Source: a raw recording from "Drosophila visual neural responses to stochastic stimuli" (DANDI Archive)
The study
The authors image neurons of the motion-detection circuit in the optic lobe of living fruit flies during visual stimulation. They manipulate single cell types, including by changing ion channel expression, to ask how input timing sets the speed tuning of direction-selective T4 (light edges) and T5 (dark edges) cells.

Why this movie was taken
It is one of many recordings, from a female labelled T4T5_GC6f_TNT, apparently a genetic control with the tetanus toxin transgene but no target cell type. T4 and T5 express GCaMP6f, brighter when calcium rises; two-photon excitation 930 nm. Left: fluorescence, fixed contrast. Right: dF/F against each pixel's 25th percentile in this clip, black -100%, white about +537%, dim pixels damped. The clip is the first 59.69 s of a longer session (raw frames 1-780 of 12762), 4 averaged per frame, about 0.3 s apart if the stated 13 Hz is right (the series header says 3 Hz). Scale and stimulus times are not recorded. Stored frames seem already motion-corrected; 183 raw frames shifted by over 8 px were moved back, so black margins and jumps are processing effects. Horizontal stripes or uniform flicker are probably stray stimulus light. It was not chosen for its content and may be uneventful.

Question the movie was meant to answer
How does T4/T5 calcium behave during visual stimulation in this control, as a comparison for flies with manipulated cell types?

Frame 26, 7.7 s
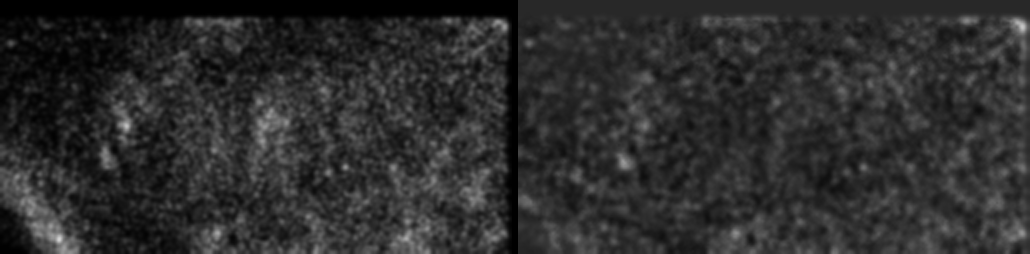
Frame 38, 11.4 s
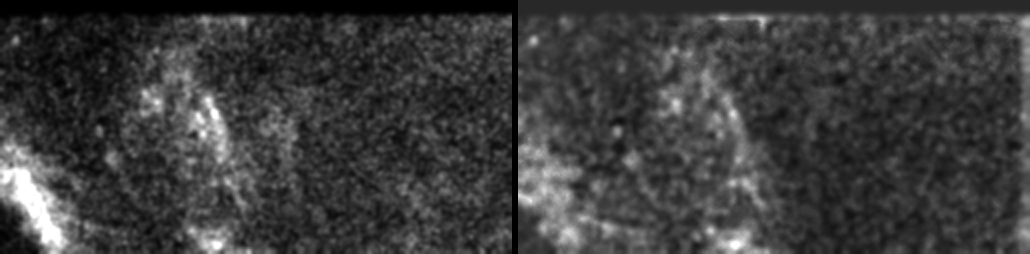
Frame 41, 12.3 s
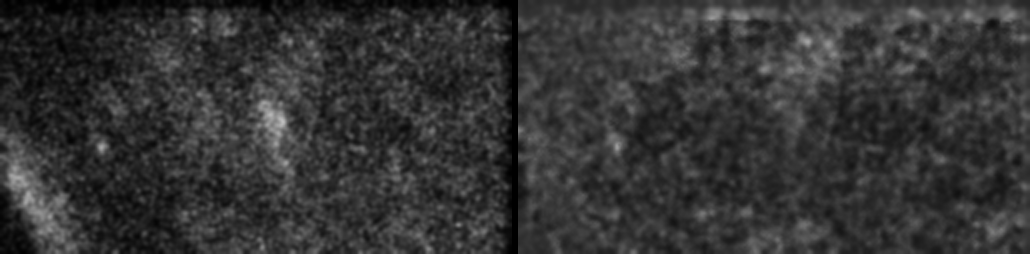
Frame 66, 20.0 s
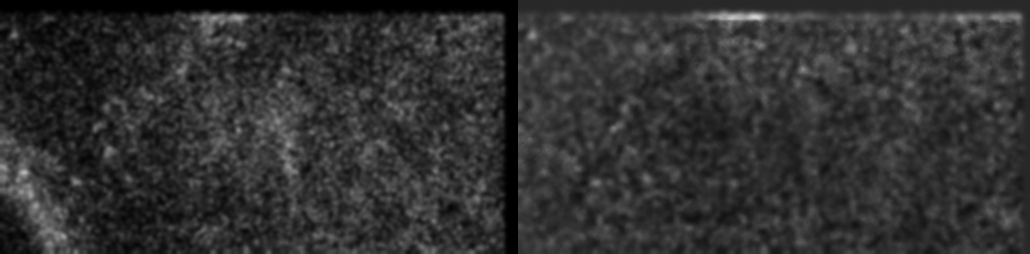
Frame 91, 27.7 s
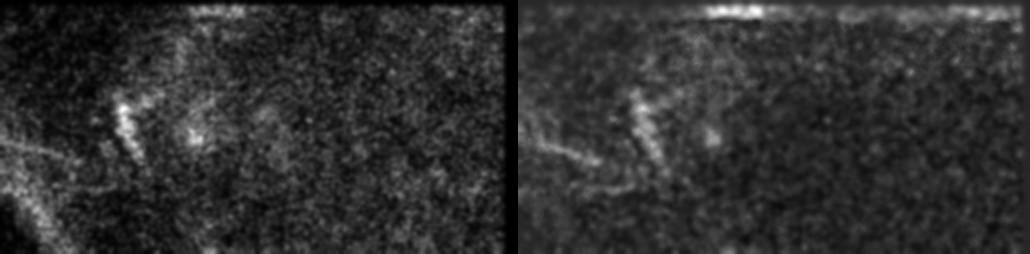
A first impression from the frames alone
The unexplained brightenings and most brain displacements recur at one phase of the inferred stimulus cycle. Seen: brightenings with no matching wave in the other flies fall at 0.9-5.5, 27.7-32.3 and 52.3-56.0 s, and the last two start about 24.6 s apart. The background light begins to rise near 8, 32 and 57 s, so all three come in the few seconds before a rise, when it is low. Lateral displacements cover most of 0.6-7.4 s, then 29.8-33 s and 53.8 s. The probable bright-screen periods (about 13.5-21 and 36.6-44 s) have almost none. The displacement at 34.2-35.4 s is the main exception. Inference: the notes treat these events as sporadic fly movement. Phase locking would instead mean that a dark screen, or the wait after a dark edge, makes this fly move, or that darkness raises activity in some T4/T5 neurites. In either case movement would be correlated with the stimulus and would not average out over repeats. Three cycles could match by chance.

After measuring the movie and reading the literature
Dark-phase brightenings recur; big displacements probably software
In one of six flies, motion-sensing neurons brightened in the same places in two of three dark periods about 24 seconds apart, but the large 'brain displacements' said to accompany this look more like image-alignment errors than movement, so the movie does not show that darkness makes this fly move.

The test that would decide this, folding unregistered frames of the whole session on the logged stimulus, cannot be run here. What follows is one minute of one fly, beside five others.

T4 and T5 cells report moving edges. Waves cross the field at about 11-14, 24-27, 33-36 and 46-48 s, weakly in this fly and clearly in most others, with a light/dark cycle near 24 s. The inferred cycle therefore holds; the edge identities are inference.

In this fly something more happens after both dark edges. The corner mass rises from about 180 to 490 units near 30 s and from about 175 to 410 near 53.5 s, with central processes. The two patterns agree (r=0.74), and no window outside the second dark period exceeds 0.36. The first dark period does not match (r about -0.35), so this is 2 of 3. None of five other flies shows it; they are quieter in dark. The mass also brightens at 11.4, 35.7 and 59.7 s. Statistics are fragile: p=0.015 overall, 0.06 in undisplaced frames after 8 s, with the phase mask chosen after looking. Alignment is good at 52-56 s, so loss of focus is unlikely there. The cause is untested.

The displacements lie in four runs, 39 frames. Their apparent phase preference (33 of 40 in dark) comes largely from the first 8 s; later it is 10 of 17, p=0.23. They also look like software. In 28 of 28 frames with a large left margin the right edge is still cut, at one place; a simulated real slide, once moved back, would fill it, and a software slide would not. Against this, other movies have no such cut edge, I have not seen the maker's code, and the displaced frames match the template less well (0.60 v 0.73). I put registration error at 0.7.

Small real movements do not settle the matter: dark is below other times overall (0.79 v 0.89 px per frame), but above them once the light rises are left out (0.66).

Processing could affect the result: four raw frames are averaged, baselines come from the clip, lost strips are black, and only the start of the session is shown. Using undisplaced frames for the baseline changes little.

Known registration failures (PMC6305597) and lights-off movement (PMC10135638) cover both halves in kind. The source paper could not be opened. What remains is a pattern repeated twice in one fly.

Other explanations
(a) Fly movement locked to darkness, causing the displacements. For: 33 of 40 frames in dark; motion without the light rises slightly higher in dark (0.79 v 0.66). Against: the edge test, 28 of 28; after 8 s 10 of 17, p=0.23; motion is low (0.40 px/frame in undisplaced pairs) in 26.5-32.5 s. About 0.1. Real movement not locked to dark: about 0.2.

(b) Activity or weak contrast upsets registration. For: 19 of 22 strongly brightened frames are displaced. Against: the 53-56 s brightening displaced one frame. About 0.4 as the trigger; inferred, untested.

(c) Dark-locked T4/T5 activity in this fly. For: r=0.74, two dark periods 24 s apart. Against: 0 of 5 other flies; first dark period differs; same mass active at three light-edge times; p=0.06 in undisplaced frames after 8 s. About 0.2.

(d) Change of focal plane. For: NCC falls to about 0.62 at 31-33 s. Against: NCC about 0.75-0.79 at 52-56 s with the same map. About 0.1.

(e) Different stimulus order. Against: the four waves fall at the same times as in other flies. About 0.03.

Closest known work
PMC6305597 (passages read): two-photon registration can fail by more than 10 px, by converging on a false optimum. Same kind of failure; no link to a stimulus is made in the passages read. This is the nearest to the displacements.

PMC10135638 (passages read): freely walking flies move more within 3 s of a sudden one-second lights-off. Nearest to 'darkness drives movement'; differs because here the dark edge is gradual and no behaviour was recorded.

PMC9651947 (abstract opening only): locomotor signals modulate a subset of Drosophila visual projection neurons; different cells.

PMC13211874, PMC8371135, PMC5582866 (titles and openings only): T4/T5 physiology; the openings do not mention dark-phase activity.

Left as new: only the repeat of one spatial pattern in two dark periods of one fly.

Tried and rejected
Dark raising activity in other flies: no, lower in 5 of 5, inconclusive in one. First brightening the same pattern: no. My first claim that true motion is not greater in dark: withdrawn as evidence, because it depended on including the light rises. Template alignment as proof of no displacement: rejected, the maker may have aligned those frames. Changing the baseline to undisplaced frames alters little (0.374 v 0.199). One script failed for a missing argument and was rerun.

